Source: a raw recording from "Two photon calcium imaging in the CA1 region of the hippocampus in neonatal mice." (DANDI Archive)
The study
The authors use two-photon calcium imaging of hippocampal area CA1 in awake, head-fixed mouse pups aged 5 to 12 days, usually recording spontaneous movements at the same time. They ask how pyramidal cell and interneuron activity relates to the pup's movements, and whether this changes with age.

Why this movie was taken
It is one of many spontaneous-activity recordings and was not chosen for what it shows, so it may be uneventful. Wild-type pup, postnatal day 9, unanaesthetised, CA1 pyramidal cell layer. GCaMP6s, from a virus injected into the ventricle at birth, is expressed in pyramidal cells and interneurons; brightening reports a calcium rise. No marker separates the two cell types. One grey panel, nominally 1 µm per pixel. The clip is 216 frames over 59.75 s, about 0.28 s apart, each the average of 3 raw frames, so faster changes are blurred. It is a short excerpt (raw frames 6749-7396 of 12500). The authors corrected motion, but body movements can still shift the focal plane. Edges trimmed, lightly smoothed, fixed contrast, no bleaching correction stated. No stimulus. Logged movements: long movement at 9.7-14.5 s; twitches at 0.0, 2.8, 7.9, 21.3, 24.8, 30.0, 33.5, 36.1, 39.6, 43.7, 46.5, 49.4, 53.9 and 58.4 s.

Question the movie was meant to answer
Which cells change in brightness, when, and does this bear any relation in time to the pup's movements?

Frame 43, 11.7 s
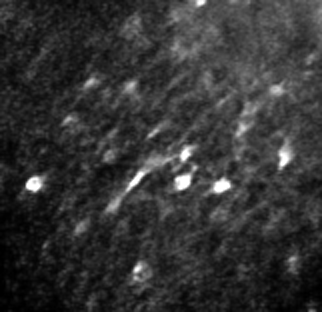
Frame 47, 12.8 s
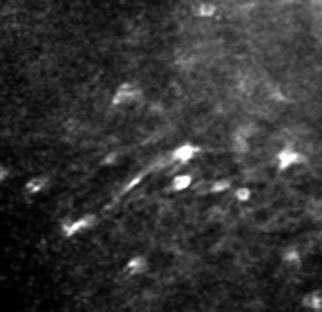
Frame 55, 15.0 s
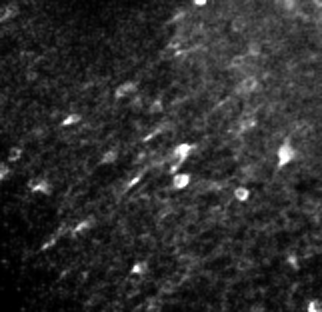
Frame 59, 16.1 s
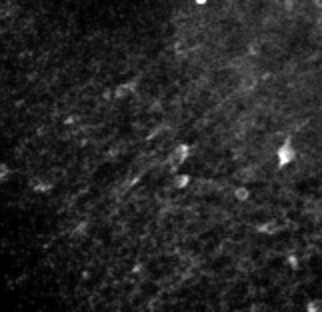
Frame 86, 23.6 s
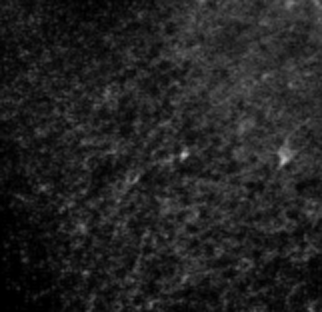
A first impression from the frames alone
Two distant somata light up together in at least four separate events, beyond the two already compared. Seen: both somata are bright at 11.7-15.3 s (long movement), 25.6-27.2 s (24.8 s twitch), 37.5 s (36.1 s twitch) and 40.9 s (39.6 s twitch), in closely matching positions judged by eye. At 37.5 s they join in while the elongated cell is dim and the lower central soma is only a speck. At 52.8 s the outer soma is bright without the lower one. The branched cell is visible with them at 37.5 and 40.9 s, and perhaps at 11.7 s. Inference: a small module may recur after movement and combine with different partners, so the set shared by 12.8 and 25.6 s need not be one fixed ensemble. The far separation makes a purely local cause less likely, although a shared focal plane could link the cells.

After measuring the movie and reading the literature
Two distant hippocampal cells often brighten together
In one minute from a single nine-day-old mouse pup, two active spots about 130 µm apart in the hippocampus brightened together after 5 of 15 logged movements (4 strongly, 1 weakly), possibly because they share a movement-related input; repeating combinations of active cells are already known in pup hippocampus.

This clip cannot say why two cells brighten together: inputs, wiring, cell type and depth were not measured, and the full recording was not available. What is seen is this. In one P9 pup, an oblique body at the dim edge and a soma in the lower centre, about 128 µm apart, rise together after 5 of 15 logged movements, 4 strongly and 1 weakly. Positions repeat within about 2 px, half-rises differ by at most one frame, and the correlation is 0.80, or 0.75 without the long movement.

Two details change. At 11-12 s the outer signal is mainly a rounder soma nearby, so that event is clean only from 14.7 s. The outer body is thin and may be a process.

Shuffling twitch segments rarely reproduces the match (p=0.0002-0.0004), even leaving out any one of four twitches (p<=0.0026) or removing texture components (p<=0.0006). Against this, correction for choosing the pair gives at most 0.003 at moderate thresholds but 0.08-0.19 at a permissive one, and an automatic pass missed the pair. The evidence is suggestive, not secure. The outer body fires without the lower soma at 45 and 52 s.

Focus is the main worry. Texture is disturbed in the 14.7 s event. Near the lower soma, the three later events share texture beyond quiet frames. Stricter masking of active cells leaves little of this, and the 31 s event has similar texture while that soma is silent. Shifts of a micrometre or two remain possible. Projection is not at issue, as this is one plane. Averaging three raw frames hides order below 0.28 s and could merge near-coincident spikes, but could not create rises lasting seconds at two sites. The excerpt is about 5% of the recording, so four events may be an unusual minute.

Partners differ in two against two strong events: the central cell at 14.7 and 25.7 s; the branched cell and a neighbour at 37 and 41 s. Partly shared input explains this as well as a 'module' would.

In other pups, 4 of 5 movies opened had one or two such pairs, usually on three events; the fifth was not testable, and under a circular-shift test only one of the five had any. The source paper treats movement responses as populations in the passages read. Graf and colleagues (PMC9762703) already report recurring motifs in pup CA1 with little dependence on distance. What is left is one P9 example, linked in time to particular movements.

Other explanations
1. COINCIDENCE plus selection by eye, with both simply movement-driven: about 20%. For: few events; corrected p 0.08-0.19 at the permissive threshold; automatic pass negative; similar pairs elsewhere. Against: twitch-segment p=0.0002-0.0004, robust to leaving out any of four twitches.
2. SHARED FOCAL PLANE: about 15% as main cause, more as a contributor. For: texture similarity falls to 0.4-0.6 during movement and is 0.66-0.74 across the 14.7 s event; removing texture lowers whole-trace r to 0.39-0.58; around O, joint-event frames resemble each other slightly more than quiet frames (0.81-0.82 v 0.76-0.79); around L, a held-out texture index in all 3 later events exceeds the quiet 95% level (0.10, 0.15, 0.20 v 0.05-0.08), O-only frames stay below it, and few still frames match it. So 'O without L' could partly reflect plane. Against: with stricter masking of active cells the index near L falls to 0.132, 0.095, 0.162 against quiet 95% of 0.115, 0.162, 0.148; the 31 s event has as high an index (0.13-0.19) with L silent (-3). Much of the effect was thus probably light from active cells. Shifts of 1-2 µm in depth are not excluded.
3. SHARED BACKGROUND: under 5%. Local subtraction; random points reach at most 0.60.
4. ONE BRANCHING CELL seen twice: under 5%. O alone at 45 and 52 s; no joining process visible.

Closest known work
NEAREST: PMC9762703 (Graf et al. 2022, eLife), opened at passages. Same: two-photon calcium imaging of CA1 in mouse pups; significantly correlated pairs (13% at P4, 23% at P11); repeating sets of active cells ('motifs': 5.9 at P4, 2.5 at P11, 7.0 at P18); correlation depends only weakly on distance, so a far pair is expected. Differs: P4, P11, P18 rather than P9; motifs not tied to single twitches in the passages read; it stresses near-random recruitment at P11. LEFT AS NEW: only one P9 example in which a pair recurs after particular movements with different partners.
PMC9363116 (source), opened at passages. Same dataset, movement-linked co-activation; population measures only.
PMC7438055 (DeepCINAC), opened at passages. Developing CA1 movies with recurrent co-activation and a warning about overlapping cells; its assembly analysis is on barrel cortex data.
PMC12695024 (Track2p), opened at passages. Pup pairwise correlations and movement; barrel cortex, across days.
PMC11489827, opened at passages. Neonatal CA1 network bursts; chemogenetic silencing, no recurring pairs in the passages read.
PMC10217913, PMC6374346: search abstracts only. Movement-linked or bilateral early sharp waves, a plausible shared drive.

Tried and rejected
Taking the large cell at (285,156) as the 'branched cell' would make the 37.5 s claim false; the seed maps and image point to (278,89), which fits the reader. Counting 11.1-12.4 s as a clean O event: rejected. The automatic pass as the only test in the main movie: not relied on, since it probably placed O's ROI on the other profile (inferred); its null is reported. A 14-of-14 joint pair in rec_15974711 was not taken as an assembly; its cause was not established. Texture regression is not decisive, since components may hold neural signal. The first local texture index was not taken as proof of a focal effect, because stricter masking weakened it. My first draft's '5 of 5' repeats was wrong and is now 4 of 5.

